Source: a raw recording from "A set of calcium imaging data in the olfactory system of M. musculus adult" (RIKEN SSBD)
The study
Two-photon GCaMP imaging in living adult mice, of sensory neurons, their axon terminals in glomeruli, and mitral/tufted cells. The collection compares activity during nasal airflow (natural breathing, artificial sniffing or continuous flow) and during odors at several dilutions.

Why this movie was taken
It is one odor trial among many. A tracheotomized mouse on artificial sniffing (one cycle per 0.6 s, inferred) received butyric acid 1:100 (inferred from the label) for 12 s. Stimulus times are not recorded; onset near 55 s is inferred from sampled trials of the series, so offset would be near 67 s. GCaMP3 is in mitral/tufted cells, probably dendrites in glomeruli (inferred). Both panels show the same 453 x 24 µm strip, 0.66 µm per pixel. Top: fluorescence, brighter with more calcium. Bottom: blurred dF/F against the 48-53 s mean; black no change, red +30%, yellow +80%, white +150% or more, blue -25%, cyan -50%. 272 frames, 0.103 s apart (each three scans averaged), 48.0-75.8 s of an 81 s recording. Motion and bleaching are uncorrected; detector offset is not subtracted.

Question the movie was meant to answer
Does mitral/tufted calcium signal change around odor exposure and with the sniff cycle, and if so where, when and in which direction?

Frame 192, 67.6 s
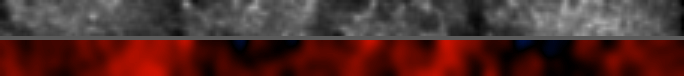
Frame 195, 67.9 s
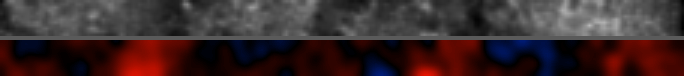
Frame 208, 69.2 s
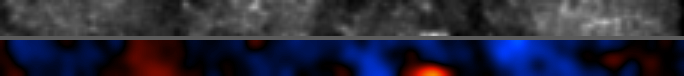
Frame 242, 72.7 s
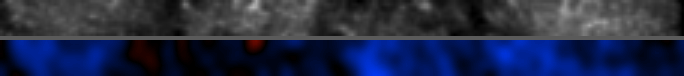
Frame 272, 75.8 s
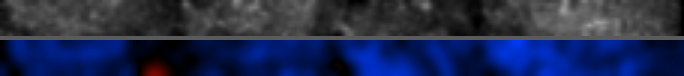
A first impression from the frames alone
The strongest odor responder loses its airflow-paced pulses after odor while less responsive neighbours keep theirs. Frames and notes: before odor the third territory pulsed with the pump by about 4% either side of its mean. During odor it gave the largest response. From about 67.6 s it misses its pulse and stays almost flat to the end, at roughly -13 to -17% on its side facing the second. The first and second still swing every 0.6 s. Bleaching or baseline drift can lower a level but cannot selectively erase a rhythm. Inference: odor and airflow drive may share a transduction step in the same sensory neurons, so odor adaptation silences both. Lasting presynaptic or postsynaptic inhibition limited to that glomerulus is the alternative. The result implies that recent odor history decides which glomeruli can report sniff timing.

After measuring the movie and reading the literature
One glomerulus loses its sniff rhythm after odor
In 4 of 4 repeats from one imaging field, the patch of mouse olfactory bulb most strongly driven by a 12-second odor lost about 70-85% of its airflow-paced calcium pulsing for the 8 seconds watched afterwards, while two other patches kept most of theirs and a fourth kept about half.

The cause cannot be tested here: the movies hold no sensory-axon imaging, blank trial or other dilution, and all four trials share one field. What can be tested is the observation, and it holds.

The nose is ventilated every 0.6 s, and mitral/tufted signal in each territory brightens with each cycle before odor. In T3, the strongest responder (mean dF/F 57-68%), that pulse is 3.6-4.1% before odor, 10.8-12.4% during it, and 0.7-1.2% after. T3 keeps 16-32% of its pulse in 4 of 4 trials, T4 42-58%, T1 75-82%, T2 71-106%. All 16 T3 columns fall below half in every trial; no T1 column and at most one of 20 T2 columns does. The pulse fails on the cycle after 67.1 s, and recovery by 75.8 s is slight at most.

Two limits narrow the claim. T4 also loses about half, so not all neighbours keep their pulses. And loss does not track odor response: T4 responds less than T2 yet loses more, the T1/T2 border responds second most yet keeps over half, and column-wise correlation is weak (-0.13 to -0.52).

Could processing make it? Averaging three scans and spatial smoothing act equally on every territory and time, so they cannot remove one region's rhythm. Two differently scaled panels agree, and an injected rhythm is recovered. The excerpt ends at 75.8 s, so duration is only a lower bound. Structure in T3 persists at 0.87-0.93, somewhat lower than before odor, and clipping is negligible. Lower calcium may reduce indicator sensitivity, but T4's left side dims as far and keeps about half.

Two mechanisms remain nearly level. Sensory adaptation (about 45%) fits strong pulses up to the last odor sniff, then failure of the weaker clean-air drive. Local inhibition or afterhyperpolarization (about 40%) fits the undershoot and its correlation with pulse loss (0.37-0.67). A bright element at T3's edge after offset in 3 of 4 trials fades while pulses stay lost, but its identity is unknown. T3's clean-air pulse might itself be residual odor.

The nearest paper opened, PMC4585128, shows that prolonged odor lowers later odor responses through peripheral adaptation; PMC8474650 shows extra adaptation and off-suppression in bulb output. What is left as new is narrow: the clean-air sniff rhythm is selectively lost after odor, most in the strongest responder. The likely source paper (Iwata et al. 2017, inferred) could not be read and may show it.

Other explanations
1. Bulbar inhibition limited to that glomerulus, pre- or postsynaptic, or afterhyperpolarization (about 40%). For: undershoot; ratio correlates with post-odor level (rho 0.67, 0.50, 0.37, 0.38); graded loss in T3 and T4; a bright element at T3's lower edge at 68-71 s in 3 of 4 trials (+0.72, +1.29, +0.93; +0.12 in other2). Against: the element dims by about 71-73 s while pulses stay lost. In other2 it is weak with equal loss, but it lies at the strip's edge and may simply be out of view, so this is weak evidence. Its cell type is unknown. Nothing here excludes slow inhibition.

2. Indicator nonlinearity at lower calcium (about 8% as main cause; may contribute). Against: T4's left side dims as far as T3 (dF/F -10 to -13% against -9 to -11%) yet keeps 47-60% of its pulse against 17-32%.

3. Focus or motion shift (under 3%). T3 structure without the bright element still correlates 0.87-0.93 with baseline after odor, but that is below 0.98-1.00 just before odor. Shifts are mostly below 1 display pixel, largest 1.6. Other regions keep 0.89-0.99 and their rhythm. All 4 trials agree.

4. Bleaching, clipping, hemodynamic dimming (under 2%): these change level, not rhythm; zero pixels in T3 at most 0.04%.

5. Pump change (under 1%): T1 and T2 still pulse.

Separate ambiguity, compatible with 1 or adaptation (about 25%): T3's clean-air pulse is a response to residual butyric acid in the line, not to airflow force. Needs blank trials.

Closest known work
Nearest opened: PMC4585128 (passages). A 30 s odor lowers later glomerular odor responses for minutes, attributed to sensory-neuron adaptation, with cross-habituation between similar odors. Same: lasting, glomerular loss after odor. Differs: probed with later odor pulses. Left as new: the probe is the clean-air sniff rhythm itself, and its loss is largest in the strongest responder and unequal among other territories.

PMC8474650 (passages): mitral/tufted output adapts more than sensory input (0.71 against 0.88), and 62 of 500 output glomeruli show complex dynamics, including off responses and suppression, not seen in input. Supports the bulbar rival; the passages read describe no loss of airflow rhythm.

PMC13116878 (passages): basal activity depends on airflow; airflow responsiveness varies by glomerulus (citing Iwata 2017). No such loss in the passages read.

PMC3578271 (passages): OFF and inhibited juxtaglomerular cells near the parent glomerulus; resembles the bright element.

PMC4672005 (passages): adapted odor coding resembles a concentration drop. PMC3610170 (passages): sniff-driven signals and habituation during odor.

PMC7378796 and PMC3027679: only reference entries matched. PMC4299258: not in the open collection.

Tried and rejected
- Dimming alone: T3 ratio is 0.21-0.38 after local normalisation.
- Gray-panel gamma or black level as cause: same ratios from the dF/F panel. It did explain why my first amplitudes were twice the first reader's; I withdraw that correction, and also the claim that the border rivals T3 in dF/F, which was a gray-panel effect.
- Insensitive measure: injected rhythm recovered, 0.0079-0.0160 against 0.0025-0.0042 observed.
- Rule 'loss follows odor response': weak across columns and broken by T4 and the border.
- Surviving rhythm in the T3-edge element: 1.2-5.3% against noise 1.0-2.1%, inconclusive; a spot in T2 pulses more after odor in all four (for example 5.9 to 17.9% in main).
- A check failed on an indexing error and was rerun as a check.

